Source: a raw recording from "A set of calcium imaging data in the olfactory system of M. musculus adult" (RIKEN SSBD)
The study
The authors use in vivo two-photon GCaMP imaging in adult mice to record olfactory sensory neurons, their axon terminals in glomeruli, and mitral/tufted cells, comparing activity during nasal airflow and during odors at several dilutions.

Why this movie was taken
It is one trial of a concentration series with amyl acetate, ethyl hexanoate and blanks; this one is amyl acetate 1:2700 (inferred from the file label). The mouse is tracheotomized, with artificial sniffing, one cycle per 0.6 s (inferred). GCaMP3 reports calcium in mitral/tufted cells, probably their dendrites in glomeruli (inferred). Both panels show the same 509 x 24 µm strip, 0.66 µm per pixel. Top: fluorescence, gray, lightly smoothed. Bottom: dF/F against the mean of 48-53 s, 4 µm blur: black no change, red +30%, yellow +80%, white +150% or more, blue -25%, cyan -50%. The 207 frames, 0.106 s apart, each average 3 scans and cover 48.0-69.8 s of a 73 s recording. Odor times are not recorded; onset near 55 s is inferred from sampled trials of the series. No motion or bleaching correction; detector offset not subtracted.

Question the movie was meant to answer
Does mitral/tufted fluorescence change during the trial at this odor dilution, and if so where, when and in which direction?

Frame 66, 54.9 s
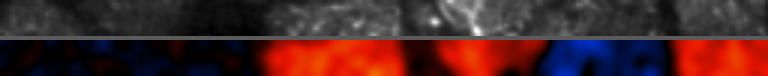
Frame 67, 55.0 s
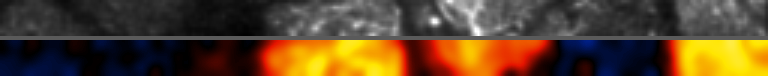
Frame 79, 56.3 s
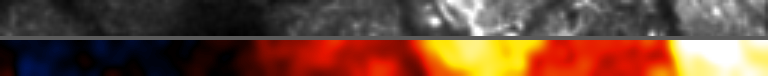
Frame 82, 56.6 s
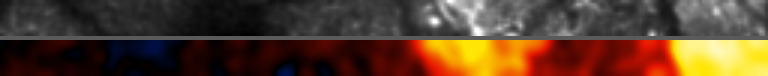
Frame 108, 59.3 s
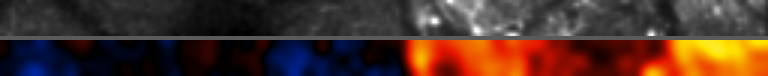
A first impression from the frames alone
One glomerulus responds twice: onset transient, suppression with almost no sniff ripple, then a delayed sustained response. The frames show a jump at 54.9 s, a peak near 110% at 55.4 s, a 5-7% low with almost no sniff ripple from 57.0 to 62.9 s, and renewed sniff-timed pulses from 63.1 s. These build to 30-50% and outlast the movie. The second phase lasts longer than the inferred odor period. Per earlier notes, 1:100 and 1:300 trials show the same first transient but stay suppressed, so the late phase may depend on concentration. Rebound, lingering dilute odor that falls back into an excitatory range, or lasting disinhibition are inferences. Off responses and odor suppression are known in the bulb; this concentration dependence in one glomerulus is the unusual part.

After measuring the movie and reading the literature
Silenced glomerulus restarts only after weak odor ends
In one trial, an olfactory glomerulus fired a brief burst when a weak fruity odor arrived, fell silent and lost its sniff rhythm, then became active again about two seconds after the odor appeared to end, which did not happen in the two trials with stronger doses.

Not tested, because the data are missing: repeats of this dose, intermediate doses, valve times, and sensory-axon activity. The event is clear; its cause and dose rule are not settled.

Mitral and tufted cells carry odor signals out of olfactory glomeruli, often pulsing with each sniff. In one trial of weak amyl acetate (1:2700), one central glomerulus rose at 54.9 s, peaked at 55.4 s and was back to baseline by 56.9 s. It then stayed below baseline for six seconds while its small airflow ripple fell from 0.035 to 0.001-0.007. At 63.1 s it restarted with sniff-timed pulses, built to about +50% dF/F and was still about a third above baseline at the end. In-plane shifts were below half a pixel, borders were sharp and neighbours behaved differently. Averaging three scans is too brief to make or erase a 0.6 s rhythm.

The transient followed by ripple-less silence occurred in 3 of 3 amyl acetate trials. The restart occurred in 1 of 1 at 1:2700 and 0 of 2 at stronger doses before the excerpt ended. The blank showed neither; ethyl hexanoate 1:8100 gave only a small early rise and dip, with its ripple kept. Other glomeruli declined at about 61.1-61.5 s, so the restart came about two seconds after the inferred odor end.

Two causes are nearly level. The first is peripheral: strong odor silences the sensory drive after about one sniff, and leftover odor restarts it as it thins. Ripple loss, sniff-timed restart and persistent pulsing in another patch fit. Against it, the transient was slightly longer at stronger doses, where block should come sooner. The second is inhibition inside the bulb, then release. A bright spot at the patch edge was active while the centre was silent and declined around its restart, and stayed active after strong doses while the centre stayed silent. Another patch sank below baseline as the centre restarted. However, the spot's fall followed the restart, and other strongly driven neighbours switched off without freeing the centre at 1:300.

On-and-off output glomeruli are already published (28 of 500; PMC8474650), as is suppression of sensitive glomeruli at high dose (PMC11908152). What I did not find in the passages read is an off response at a weak but not a stronger dose, preceded by near-loss of the airflow rhythm. The presumed source paper and three key papers were not readable, so novelty is uncertain.

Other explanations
1. Inhibition within the bulb during odor, then release or rebound (about 40%). For: published ON-plus-OFF output glomeruli and dose-dependent suppression. The edge spot at x=408-424 climbs while the centre is silent (0.78 at 57-61 s, 1.13 at 61-63 s) and falls to 0.41 at 64-67 s as the centre restarts; at 1:100 and 1:300 it stays at about 1.2-1.5 while the centre stays silent. The patch at x=560-640 falls to -26% at 64-67 s at 1:2700 but stays strongly excited after 1:100. Against: the spot is still at 1.02 at 63-64 s, when the centre has already restarted, so its fall follows rather than leads; its cell type is unknown. The right glomerulus is near baseline by 62.4 s, before the restart, and in the 1:300 trial the left one switches off by 61.2 s while the centre stays silent. The rival survives.
2. Delayed recurrent or centrifugal excitation, or a trial-specific state change (about 10%). For: one trial only. Against: confined to one patch with a sharp border.
3. Chance or spontaneous event (about 5%). In the blank and ethyl hexanoate trials the largest 3.5 s mean is 0.059 and the maximum after 62 s is 0.14, against 0.90. Only two control trials.
4. Imaging artefact (under 2%). In-plane shift at most 0.4 px and neighbours unaffected. A depth shift cannot be measured from one plane, but would not give a sniff-timed change limited to one patch.

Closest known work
Nearest: PMC8474650 (Storace and Cohen 2021; opened): 28 of 500 mitral/tufted glomerular measurements showed both an on and an off response, and complex types were not seen in sensory input, which favours a bulbar origin. Same: ON then OFF in an output glomerulus. Left as new here: near-loss of the airflow ripple between the two, and an OFF phase seen at the weak but not the two stronger doses (one trial each).
PMC11908152 (Subramanian 2025 preprint; opened): nearly half of glomeruli are non-monotonic with dose, more so in sensitive ones, explained by inhibition; it measures amplitude during odor and says the drop is not rapid adaptation.
PMC3578271 (opened): OFF responses in juxtaglomerular cells; some ON cells become inhibited at high dose. Single cells; no dose-gated OFF in the passages read.
PMC4219419 (opened): mitral cells occasionally show off-responses; none detected in tufted cells.
PMC6397952 (opened): some mitral/tufted cells respond to concentration decrements.
PMC5890244 (opened): a high-affinity ligand gives a stereotyped early transient, then diverse responses; raising another ligand's dose can reverse excitation.
PMC12236928 (opened): earlier glomeruli suppress outputs of later ones; here the suppressed patch is among the earliest responders.
PMC9925048 (opened): offset motif in locust sensory neurons.
PMC4672005 (opened) and PMC3610170 (opened): temporal change with dose and adaptation; apparent offset responses from sniff bursts, which artificial sniffing makes unlikely here.
Leads not readable: Lecoq 2009 PMC6666444, Patterson 2013 PMC3761593, Ghatpande and Reisert 2011 PMC3098702. By title or memory they concern peripheral adaptation at high dose, odor afterimages and sensory-neuron firing.

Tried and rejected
In-plane motion and splicing: shift at most 0.4 px, no identical consecutive frames. Saturation: at most 0.04% of pixels; the dF/F panel was decoded independently of the gray panel. Processing: three-scan averaging (0.106 s) is short against the 0.6 s sniff, so it cannot create or remove the ripple; the 4 µm blur could only soften borders, and the less-blurred gray panel shows the same event; both dF/F scales share the 48-53 s baseline, which is stable. The excerpt ends at 69.8 s of 73 s, so the end of the second response, and a later restart after the strong doses, are not seen. Bleed from neighbours: sharp borders and different timing. Spontaneous fluctuation: nothing comparable in two control trials. Ripple loss as a measuring failure: the same measure finds 0.046-0.054 in the blank's central patch to the end. Different dendrites in the two phases: undecided, because resting brightness confounds the map correlation. A fifth movie was refused.

